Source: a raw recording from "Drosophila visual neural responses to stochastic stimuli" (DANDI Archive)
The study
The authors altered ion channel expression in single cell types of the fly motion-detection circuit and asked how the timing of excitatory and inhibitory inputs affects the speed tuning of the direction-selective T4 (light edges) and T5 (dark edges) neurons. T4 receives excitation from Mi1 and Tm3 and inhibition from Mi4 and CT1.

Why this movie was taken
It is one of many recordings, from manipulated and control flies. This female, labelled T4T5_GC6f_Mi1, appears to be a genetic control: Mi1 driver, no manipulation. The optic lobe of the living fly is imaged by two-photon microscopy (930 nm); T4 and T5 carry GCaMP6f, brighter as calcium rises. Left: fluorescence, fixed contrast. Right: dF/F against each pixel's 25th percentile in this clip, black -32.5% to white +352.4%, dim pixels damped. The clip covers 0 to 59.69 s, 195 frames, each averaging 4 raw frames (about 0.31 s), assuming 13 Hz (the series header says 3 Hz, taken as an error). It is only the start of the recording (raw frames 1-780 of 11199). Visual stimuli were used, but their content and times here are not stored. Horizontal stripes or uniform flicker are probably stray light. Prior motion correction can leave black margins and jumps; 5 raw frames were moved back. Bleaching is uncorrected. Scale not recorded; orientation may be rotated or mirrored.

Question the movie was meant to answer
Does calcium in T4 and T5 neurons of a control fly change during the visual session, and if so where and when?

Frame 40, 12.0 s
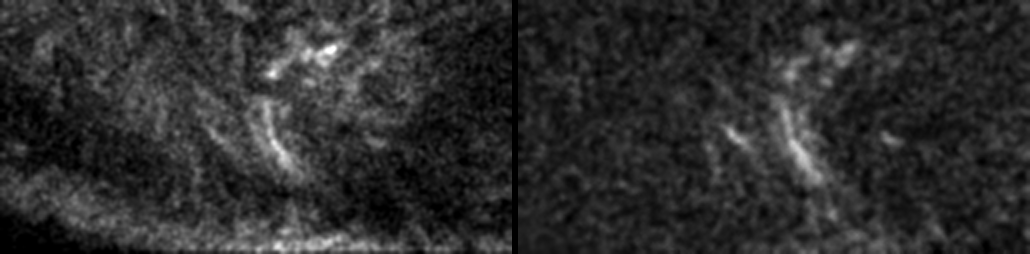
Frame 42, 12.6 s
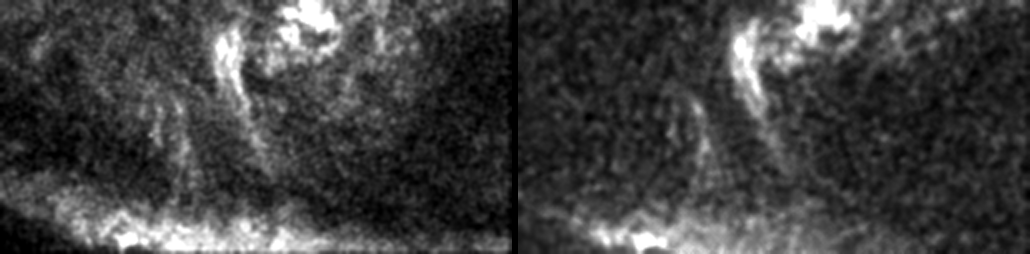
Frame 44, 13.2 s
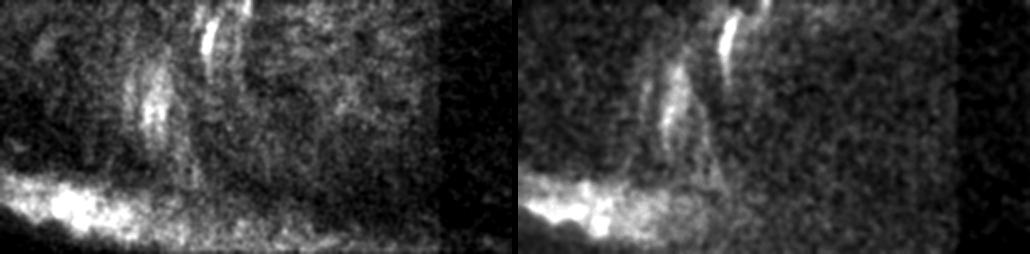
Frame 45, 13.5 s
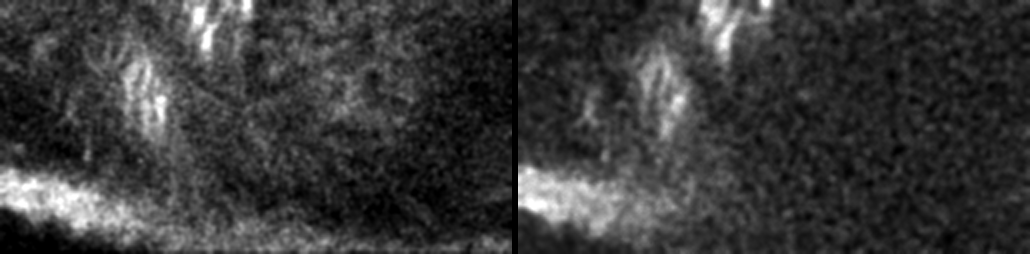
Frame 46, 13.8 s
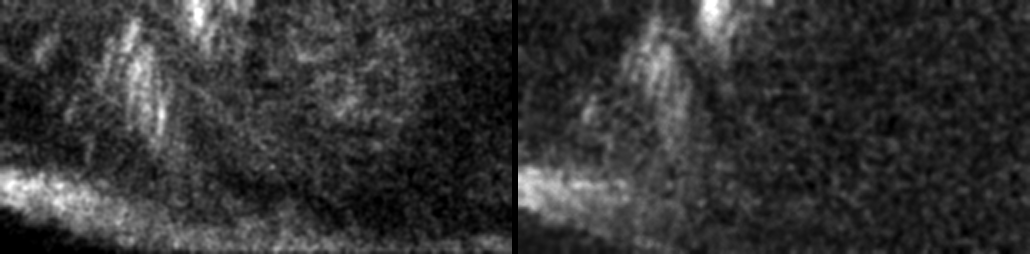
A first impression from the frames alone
Strong direction asymmetry confined to one compartment. Frames: the border cluster saturates the dF/F scale at 12.3-12.6 s in the first wave but reaches only about 50% above rest at 34.5 s in the second, while the band and the far strand are strongly driven both times. Known: a dendritic layer holds all four T4 (or T5) direction subtypes, while each lobula plate layer holds one. Inference: pooled dendrites and mixed axons would look non-selective while a single-layer terminal field looks selective, so this field may contain the transition from mixed to direction-sorted signals. Terminal calcium might also be suppressed locally in one direction although axons are active.

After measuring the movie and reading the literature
Probable nerve endings prefer one of two sweeps
In one fly, a patch of probable nerve endings lit up about three times more strongly during one of two opposite sweeps of activity than during the other, while the middle of the nearby band responded almost equally, as the known wiring of one direction per layer would predict.

T4 and T5 cells detect visual motion. By established anatomy, dendrites of all four direction subtypes share one layer, while each axon ends in one of four lobula plate layers, each with one preferred direction. The first reader saw a cluster at the edge of the patch flare in a first wave and respond modestly in a second, and suggested that directions become sorted there.

First, what could not be tested. Stimulus logs, an anatomical stack and repeats in the same direction are missing, so layer identity, true direction and cause are inferred. This is one sweep each way in one fly.

The asymmetry itself is seen. Cluster dF/F peaked at 1.79 in frame 41 and 0.56 in frame 113, a direction index of 0.53. Clipping makes this a lower bound. The waves run opposite ways along the band. Among tiles peaking at the same moments, 41 cluster tiles have a median index of 0.49 and 92 band tiles 0.10; 30 of the 41 exceed every band tile. Averaging four raw frames could blunt brief peaks, but integrated responses agree (0.37 v 0.11). A single plane could miss opposed layers, and can overrepresent one subtype. Smoothing and the percentile baseline are common to both waves and cannot reverse the comparison.

Several measurements go against the claim as written. The bias is not confined: 79 of 159 fibre tiles and 30 of 195 band tiles exceed 0.3, and the far strand halves (1.46 v 0.71). Only 5 of 627 tiles strongly favour the second wave, so an opposite layer is not visible here and a somewhat weaker second response may contribute. Upper-right patch and mid-band stay balanced, so this cannot be the whole cause.

In other flies the evidence is mixed. Preferences cluster in space in 4 of 4 measurable movies (0.62-0.76 v shuffled at most 0.08), with both preferences well represented. Opposed strips are visible in 3 of 5 movies, though their boxes were drawn on the preference maps, so the medians in a check are selected. The key contrast, terminals more selective than band, holds in 1 of 2 other testable flies: rec_15982558 yes, rec_15983036 no (band median |index| 0.28 v 0.20 elsewhere).

Layer-wise direction preference is established. The nearest paper opened is a review of the original imaging (PMC7069908); PMC8769539 maps terminals with the same sensor. Nothing is left as new beyond another example. The source paper could not be opened. Local suppression at terminals remains untested, because strands could not be traced to their endings, and nothing measured requires it.

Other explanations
1) Sampling bias: the plane holds more axons of the wave-1 subtype (about 60% as a contributor; compatible with the main reading). For: 79 of 159 fibre tiles above 0.3, 14 below -0.1.
2) Weaker second stimulus or run-down (about 15% as main cause). For: only 5 of 627 tiles favour wave 2 strongly; band left end falls 41%. Against: low strands 0.95 v 1.09, band columns 1.84 v 1.84 and 1.47 v 1.47, upper-right patch 0.97 v 0.93. It could add a general lean but not the cluster-band gap.
3) Focus or motion (about 3%). Shifts <=1.5 px; quiet patch stable; left-area dip at frames 45-47 comes after the cluster peak.
4) Different edge polarity in the two waves (about 7%). A band of only T4 or only T5 dendrites should lose one response; it does not, but band identity is inferred.
5) Local suppression at terminals (about 3% as a needed cause). Strands could not be traced to terminals, so it is untested.

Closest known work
Nearest opened: PMC7069908 (opened), a review of Maisak et al. 2013: T4/T5 calcium imaging gives a different direction in each lobula plate layer; dendrites lie in medulla layer 10 or the lobula. Same: layer-sorted preferences. Differs: gratings, known stimulus and anatomy. Left as new: nothing beyond another example.
PMC8769539 (opened): GCaMP6f terminals in layers A-D, ON/OFF edges; A and B oppositely tuned. Differs: terminals only, known directions.
PMC5047565 (opened): terminal maps for cardinal and diagonal motion; no band comparison in the passages read.
PMC12488493 (opened): T4 subtypes and layers, mainly anatomy.
PMC5582866, PMC6797552: seen in searches, not opened. Maisak et al. 2013 not opened.

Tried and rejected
Focus or drift. Clipping as the source: it hides part of the asymmetry. Peak clipping by 0.31 s averaging: integrals agree. Uniform weakening of wave 2: time-matched band and upper-right patch stay balanced. Confinement to one compartment: rejected (79 of 159 fibre tiles). Hand-drawn strips in other movies were circular; replaced by whole-field counts and a shuffle test. Searches for a terminal-versus-axon result found no direct match.

